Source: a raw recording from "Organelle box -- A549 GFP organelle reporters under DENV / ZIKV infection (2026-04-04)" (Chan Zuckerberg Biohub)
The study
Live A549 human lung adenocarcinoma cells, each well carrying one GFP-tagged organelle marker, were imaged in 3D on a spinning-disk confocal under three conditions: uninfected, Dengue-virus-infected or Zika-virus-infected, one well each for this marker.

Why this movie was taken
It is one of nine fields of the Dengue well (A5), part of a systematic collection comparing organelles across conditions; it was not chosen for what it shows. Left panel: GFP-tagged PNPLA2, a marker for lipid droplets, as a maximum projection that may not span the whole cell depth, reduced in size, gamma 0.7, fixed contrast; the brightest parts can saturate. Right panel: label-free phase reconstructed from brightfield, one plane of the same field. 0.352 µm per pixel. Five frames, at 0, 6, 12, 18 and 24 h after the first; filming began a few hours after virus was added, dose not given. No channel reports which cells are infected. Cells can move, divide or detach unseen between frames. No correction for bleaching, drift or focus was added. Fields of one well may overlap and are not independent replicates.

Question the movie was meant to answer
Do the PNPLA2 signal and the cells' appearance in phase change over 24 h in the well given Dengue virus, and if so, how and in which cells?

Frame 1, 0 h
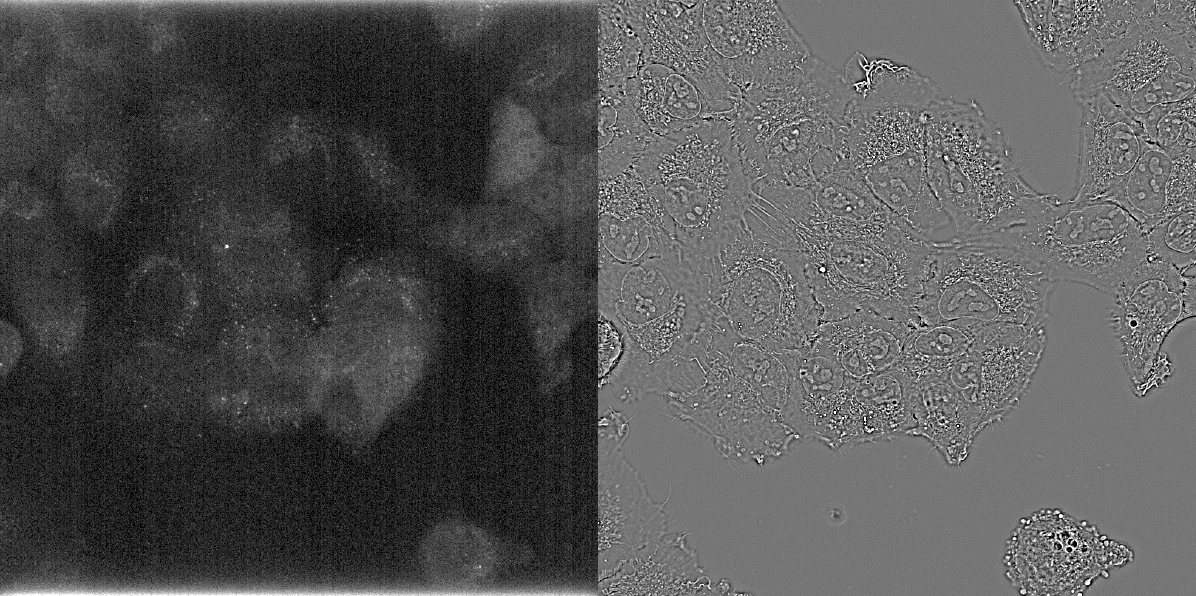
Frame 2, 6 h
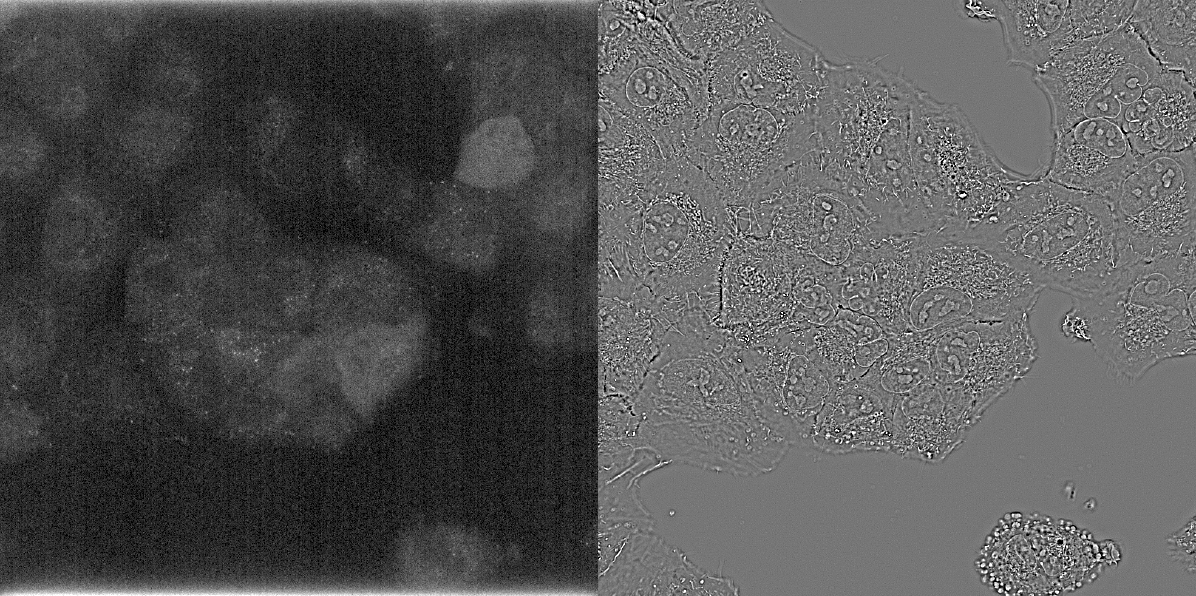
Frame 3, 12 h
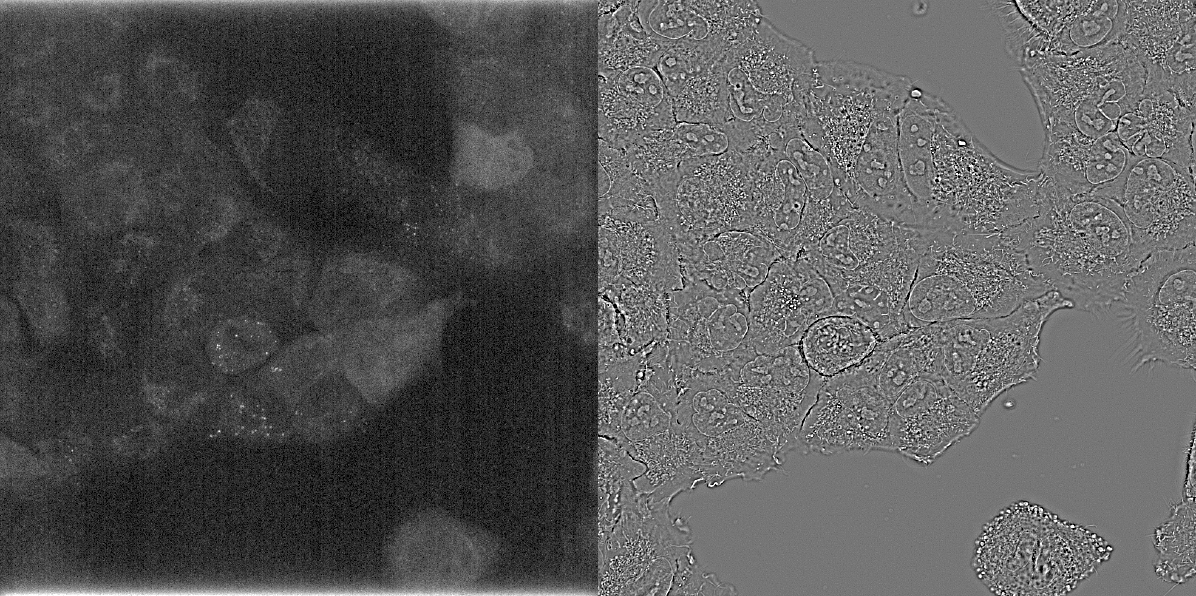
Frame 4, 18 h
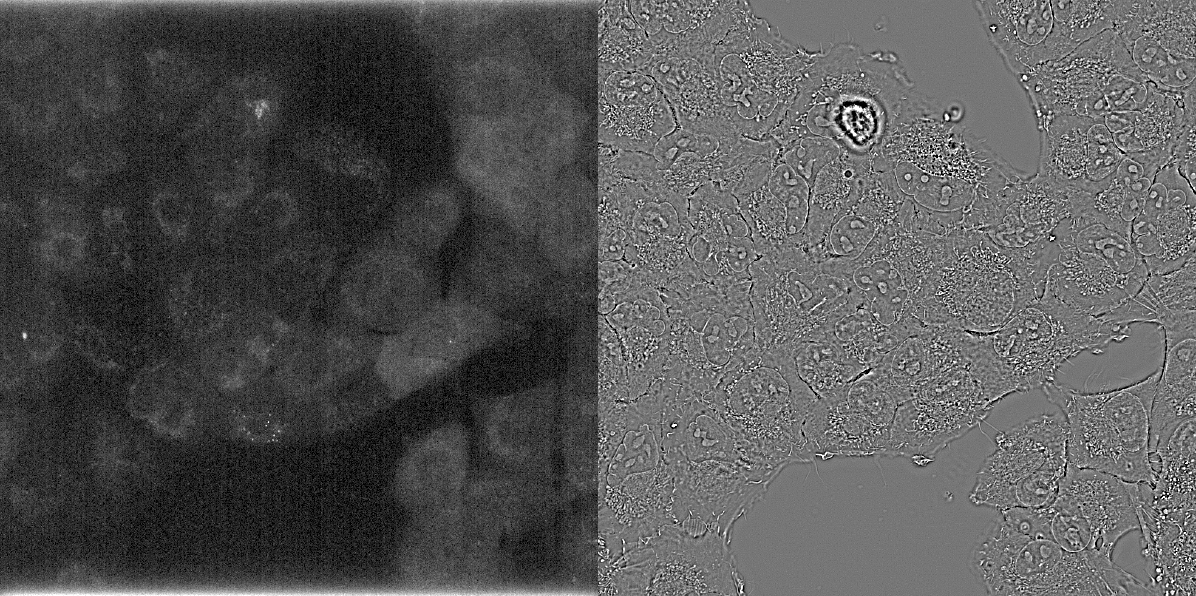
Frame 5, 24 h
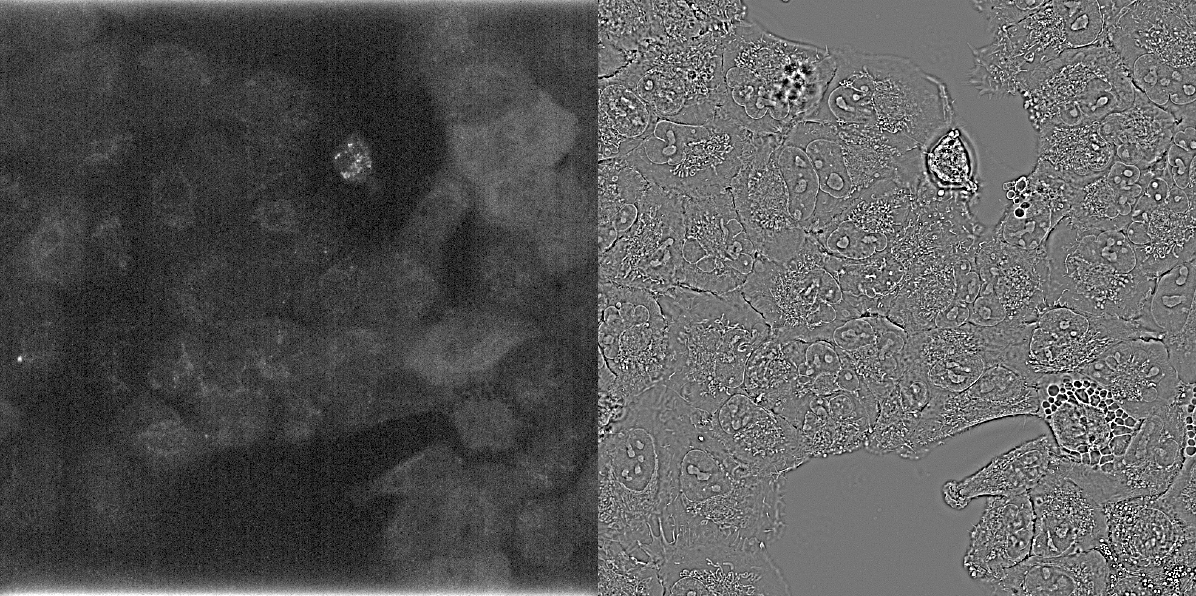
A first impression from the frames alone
A flat cell beside a closing gap may have become foam-like in under 6 h, with PNPLA2 kept to a central island of cytoplasm. Seen: at 24 h one cell has a broad belt of close-packed, partly faceted round vacuoles around a compact centre. Diffuse PNPLA2 fills the centre and is low in the belt, with no bright vacuole rims. At 18 h nearly the same place holds the enclosed gap and an ordinary flat cell with a clear outline and no such vacuoles. Inference: if that flat cell is the precursor, vacuolation took less than 6 h and happened where the gap was sealed. Swollen macropinosomes, swollen endosomes and ER dilation all fit. The missing rims argue against lipase-coated droplets. Known: flavivirus infection remodels ER, and Zika can cause ER-derived vacuolation, but this cell's infection status is unknown. Gap closure offers a non-viral alternative, through membrane and fluid uptake by a cell spreading into the gap.

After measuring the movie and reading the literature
Foam-like cells appear late in virus-exposed wells
At the last time point, about three cells in each of two out of three Dengue-well fields, and three in one Zika-well field, held many bubbles that look watery, while two uninfected fields had none although more empty space closed there; this speaks against a sealing gap as the cause, but cannot prove that virus is.

Three tests that the claim needs cannot be run here: which cells are infected, what membrane bounds the vacuoles, and what happened between 18 and 24 h.

What is seen is clear. At 24 h one cell carries a belt of close-packed vacuoles, mostly 1.4 to 3.4 µm by threshold, around a compact core. The flat cell at that place at 18 h has none. That it is the parent is inferred: outlines overlap by 67% and large stage drift is unlikely, but summed GFP also fits a neighbour roughly.

The PNPLA2 reading needs correcting. The core equals a neighbouring cell body (166 and 165), and the belt is close to thin cytoplasm (119 and 125; gap 63). PNPLA2 is displaced by vacuoles, not gathered into an island. Walls between vacuoles are brighter than interiors (134.6 against 107.7) yet dimmer than the core, as expected of thin cytosol; a weak lipase coat is not excluded. Projection blur limits this test. Vacuole centres are dark, whereas presumed lipid-rich granules have bright centres, so they are probably watery.

By unblinded eye, in-focus vacuolated cells at 24 h number 3, 3 and 2 mild in DENV_2, DENV_0 and DENV_4, 3 in ZIKV_3, and none in two uninfected fields. The dense belt is found only in DENV_2 and DENV_0; Zika cells have larger chambers, some perhaps outside the cell. Evidence goes the other way too: small vacuole groups were present at 0 h in one DENV_2 cell, where they cleared by 12 h, and in one uninfected_5 cell. DENV_4 has no foam. Three of four infected against none of two control fields has a chance of 0.2.

Gap closure is an unlikely cause. Controls closed more gap in the last 6 h (13.4% and 6.9% of the field against 2.5 to 5.6%) without foam, and the clearest DENV_0 foam cell lay 92 µm from a detected gap. Still, two of three clusters in the main movie lay within 13 µm of its gap.

Late vacuolation associated with flavivirus exposure is the best explanation, about 50% likely; stress in single wells and dying cells remain. Zika is known to cause ER-derived vacuoles (also 26, 32), Dengue vacuolates blood monocytes, and a drug vacuolates A549 cells through macropinosomes. What is left as new is the dense belt in a few A549 cells of a Dengue-given well. Neither the record nor open papers found report it; the primary Zika paper could not be opened.

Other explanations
1. Well-specific stress (medium, evaporation, phototoxicity, crowding), about 0.2. FOR: one well per condition; sudden at the last frame; vacuoles also seen early and in an uninfected cell. AGAINST: two wells show it, patchily; a control reaches similar confluence (gap 1.3%).
2. Dying or shrinking cells, with surface blebs or fluid trapped between cells, about 0.15. FOR: ZIKV_3 chambers at (370,260) and (505,265) look as if they lie between a compact core and its neighbours; out-of-focus clumps are common in infected wells. AGAINST for the main cell: close-packed septa with GFP in register. One phase plane cannot settle it.
3. Gap closure with membrane and fluid uptake, about 0.05. FOR: two of three clusters in DENV_2 were 2 and 13 µm from the 18 h gap (median for cell pixels 30 µm), the third 22 µm; one DENV_0 and the ZIKV_3 cell also border a gap by eye. AGAINST: uninfected fields closed more gap from 18 to 24 h (13.4% and 6.9% of field) than infected ones (4.0, 3.0, 2.5, 5.6%), with 0 foam cells; the best DENV_0 foam cell was 92 µm from a detected 18 h gap, median 48 (small gaps missed); foam outline overlies former gap by 4%.
4. Enlarged lipid droplets, about 0.05: dark centres, no coat brighter than cytosol; but walls do exceed interiors, GFP is dim, so a weak coat is not excluded.
5. Within any of these, dilated ER against swollen macropinosomes or endosomes is undecided. A549 has active K-Ras and forms macropinosome vacuoles under a drug.
IMAGING ORIGIN: the GFP maximum projection and blur could flatten belt contrast and hide thin rims. Phase is a single high-pass-like plane, so out-of-focus material can mimic vacuoles; in-focus septa in the main cell make that unlikely there. Five frames cannot show the sequence.

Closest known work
Nearest opened: PMC6971992 (passages), review: Zika forms extensive ER-derived vacuoles seen by time lapse and electron microscopy, with paraptosis-like death, blocked by PI3K/Akt inhibition (citing Monel 2017). Same: massive vacuolation by a flavivirus. Differs: Zika, other cells, no PNPLA2.
PMC5470047 (Monel 2017, primary): tried, not in the open collection; known here through citations only, so whether it tested Dengue is unchecked.
PMC9555206 (passages): Zika vacuoles in neural progenitors; says Monel saw them in HeLa, fibroblasts and astrocytes. Differs in virus and cell.
PMC7508361 (passages): paraptosis-like vacuolation in Zika-infected myoblasts. Differs in virus and cell.
PMC8121593 (passages): Dengue exposure vacuolates blood monocytes at 24 h (82.5% against 24.1% mock), linked to TNF-alpha. Same virus; differs in cell and without virion release.
PMC9267113 (passages): A549 macropinosome vacuolation by Jaspine B. Same cell line, non-viral.
PMC10171163 (abstract only): virus-triggered lipophagy; no vacuolation in the abstract.
Left as new: only the dense foam belt in a few A549 cells of a Dengue-given well.

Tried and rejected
Whole-frame registration gave a 36, 54 px shift, rejected by gap-mask matching, best at 0 to 5 px. Precursor matching by summed GFP did not discriminate. A first dark-blob counter was replaced by one needing a bright rim; it still counts out-of-focus clumps and misses large Zika chambers, so eye counts were added, unblinded. The first wall-interior GFP comparison (122.5 against 116.2) ignored the panel offset. A nucleolus test point in a check missed its target and is ignored. My earlier statement that uninfected fields had no vacuoles at any time was wrong and is narrowed to 24 h. Saturation negligible (under 0.05% of GFP pixels).

